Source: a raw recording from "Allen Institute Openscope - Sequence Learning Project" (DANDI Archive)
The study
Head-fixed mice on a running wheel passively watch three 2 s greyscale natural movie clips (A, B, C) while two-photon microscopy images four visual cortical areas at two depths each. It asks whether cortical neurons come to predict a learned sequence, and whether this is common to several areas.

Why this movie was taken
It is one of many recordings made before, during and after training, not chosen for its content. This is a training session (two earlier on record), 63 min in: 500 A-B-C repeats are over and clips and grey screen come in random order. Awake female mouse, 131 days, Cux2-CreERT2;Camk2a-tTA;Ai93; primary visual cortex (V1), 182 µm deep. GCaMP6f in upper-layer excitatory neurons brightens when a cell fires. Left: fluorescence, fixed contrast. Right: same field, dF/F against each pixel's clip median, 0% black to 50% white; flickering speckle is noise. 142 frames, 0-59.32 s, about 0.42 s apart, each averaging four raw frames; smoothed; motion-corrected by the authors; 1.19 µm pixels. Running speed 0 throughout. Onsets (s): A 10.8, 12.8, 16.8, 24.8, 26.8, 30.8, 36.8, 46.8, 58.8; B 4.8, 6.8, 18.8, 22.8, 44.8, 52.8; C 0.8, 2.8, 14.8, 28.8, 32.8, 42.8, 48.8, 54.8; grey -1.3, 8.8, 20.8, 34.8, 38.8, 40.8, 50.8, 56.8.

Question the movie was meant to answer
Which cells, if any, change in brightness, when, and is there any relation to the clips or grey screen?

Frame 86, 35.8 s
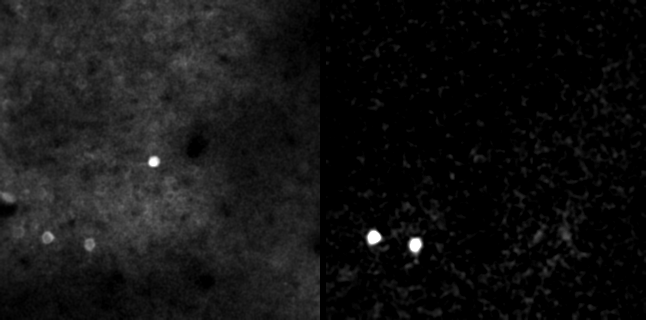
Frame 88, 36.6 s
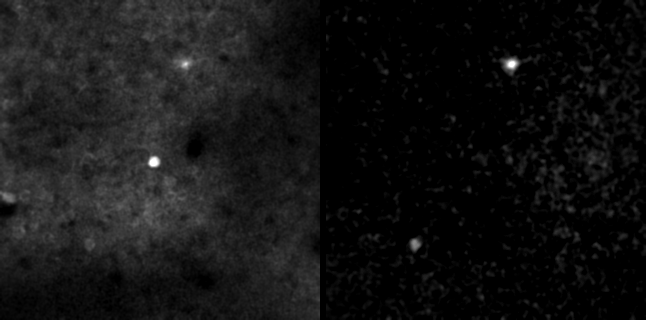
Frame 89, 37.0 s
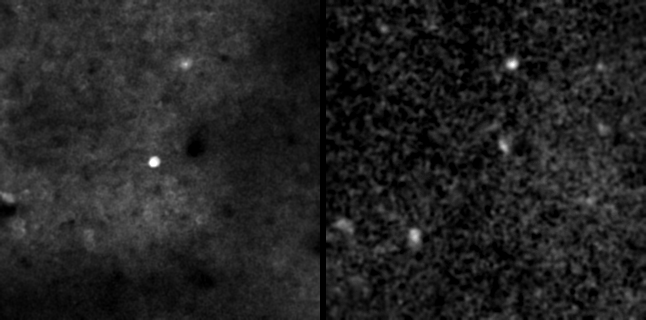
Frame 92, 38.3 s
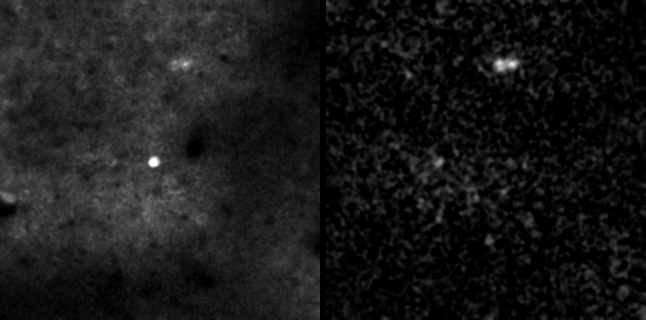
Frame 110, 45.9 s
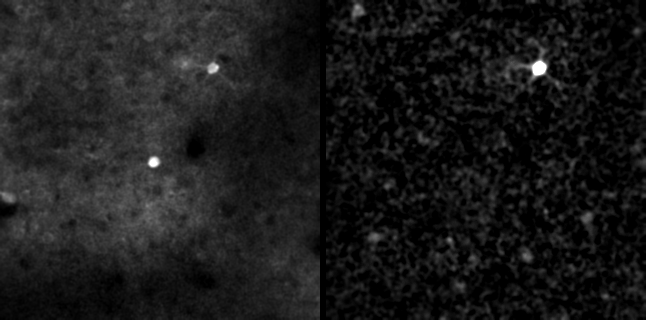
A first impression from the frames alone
One neuron fires soon after grey replaces C, in all three sampled cases. Seen: the same soma is active within about 1 s of grey at 34.8, 50.8 and 56.8 s, all following C, and does not burst in the four greys that followed A, B or grey. The third response is clearly weaker and comes only 6 s after the previous post-C grey began. It did not fire when B replaced A after C at 44.8 s. Inference: an offset response to the last image of C, an omission signal for the A that training placed next, or chance. Which companions fire changes each time. The weaker third event could reflect adaptation or a fading expectation.

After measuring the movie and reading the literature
One V1 neuron brightens when grey follows C
One mouse visual-cortex cell lit up within about a second of all three switches from movie clip C to a blank screen, but it also fired at two other moments and at none of three such switches two days later, so an ordinary "picture went off" response, chance and a learned expectation cannot be told apart.

The test that would decide this cannot be run: averaging the cell over every C-to-grey switch of the session, before and after training. The one repeat available went against the claim.

What is seen is one cell of 226 detected spots. Its ring-shaped soma brightens to 68%, 81% and 26% above baseline within about a second of 3 of 3 greys that follow C. Noise is 2.6%, movement at most 0.2 pixel, and nothing saturates. None of four other greys evokes a burst, and none of five endings of C into another clip does. Frame averaging blurs timing to 0.42 s but could not create bursts on one soma. The short excerpt could create the rule, because it holds only three such switches.

Two events spoil the clean picture. The soma also fires at 0.8 s, as the first grey gives way to C, nearly as strongly as the third event. What preceded that grey is unknown. It bursts again as B replaces the second post-C grey. A bump at 37.4 s comes partly from a second soma touching it.

For this cell alone, shuffling labels gives P = 0.0014. Asking only about C-to-grey across the field gives 0.002 to 0.024. Allowing for any grouping of stimuli, P runs from 0.004 to 0.65, depending on the window and threshold. The low values use windows that leave the 0.8 s event out; with it counted P is about 0.6. The same detector finds stronger clip-locked cells, one firing in seven C presentations.

The same neuron is recognisable two days later (pattern correlation 0.94). It was silent at 3 of 3 C-to-grey switches, at most 2.5 sd. This counts mildly against, since the plane differs slightly and most matched cells were weaker too. In 0 of 5 other movies did any cell answer two or more such switches, each holding only one to three.

The end of C and the missing A happen at the same instant, so offset and omission accounts predict the same trace. The nearest paper opened describes grey-responsive cells and activity about 300 ms after grey onset, largely unchanged by training, in the same layer. Another explains omission activity by OFF responses and timing. Left as new is only the dependence on the preceding clip, in one cell. Fading cannot be judged, as the second of three responses was the largest.

By inference: offset response about 52%, chance or state about 38%, learned omission about 7%, artefact about 3%. I found no paper reporting this dataset.

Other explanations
(1) Chance or state-driven bursting that fell on the three greys: about 38%. FOR: the setting-dependent P, extra bursts at 0.8 and 53.0 s, 0 of 3 two days later. AGAINST: similar latency in all three; 0 of 4 other greys and 0 of 5 other C endings; C-to-grey-only P 0.002-0.024. Pupil and eye position are not available here.
(2) Learned omission signal for the expected A: about 7%. FOR: 500 A-B-C repeats had just ended. AGAINST: silent when B or C took A's place (2.8, 4.8, 44.8 s), though those are substitutions. Greys that omit C or B evoke nothing, which a cell specific to A would also show. Only 1 of 107 B-responsive cells fired exclusively to an omission in a published sequence task; V1 spiking showed no true omission response in another. Needed test (same transition before training) not available.
(3) Adaptation or fading expectation for the weak third event: not testable with three amplitudes (68, 81, 26%); the second was the largest.
(4) Movement, bleed-through or display artefact: about 3%. AGAINST: shifts at most 0.2 px; ring-shaped soma. The upper neighbour explains part of the 37.4 s bump only.

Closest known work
Nearest: PMC10849505 (opened). Same: mouse V1 L2/3 two-photon, trained sequence, grey-responsive cells, a subpopulation active about 300 ms after grey onset, largely unchanged by training. Differs: 250 ms gratings, grey always after the sequence, omission meant holding the previous image, many-trial averages. Left as new here: only that one cell's grey burst depended on which clip came before, on three trials.
PMC12094227 (opened). Same: OFF response versus omission in visual cortex; finds offset-peaking and stimulus-suppressed clusters and favours OFF or rebound plus timing. Differs: spiking data, go/no-go task, brief images.
PMC4537103 (opened). Same: delayed V1 activity after a stimulus. Differs: brief grating flashes; late LFP activity not evident for flashes over 200 ms.
PMC12953763 (abstract only). Omission differs from offset responses in mouse auditory cortex; other modality.

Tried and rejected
- Circular-shift null gave P = 0: too lenient, since the observed windows were fixed after looking. Label shuffles used instead.
- A single field-wide P: rejected, because it moves from 0.004 to 0.65 with window and threshold.
- Population offset wave: C-to-grey recruits 3.7 cells against 4.0 for greys in general and 11.0 for clips; none in this field. The running PM mouse had 21 at its single C-to-grey; n = 1, not used.
- Left neighbour (47, 237) as a partner: also fires around B-to-grey and in six presentations.
- Detector control: it finds clip-locked cells, e.g. (109, 98) in seven C presentations.
- A second burst as grey ends (0.8, 53.0, weakly 58.9 s): post hoc, not tested.
- Averaging or excerpting: four-frame averaging blurs timing to 0.42 s and leaves it open whether the 0.8 s event began before C, but cannot create a burst on one soma. dF/F against the clip median does not matter, as the raw panel shows the bursts. The 59 s excerpt could produce the apparent rule, by holding only three C-to-grey switches.

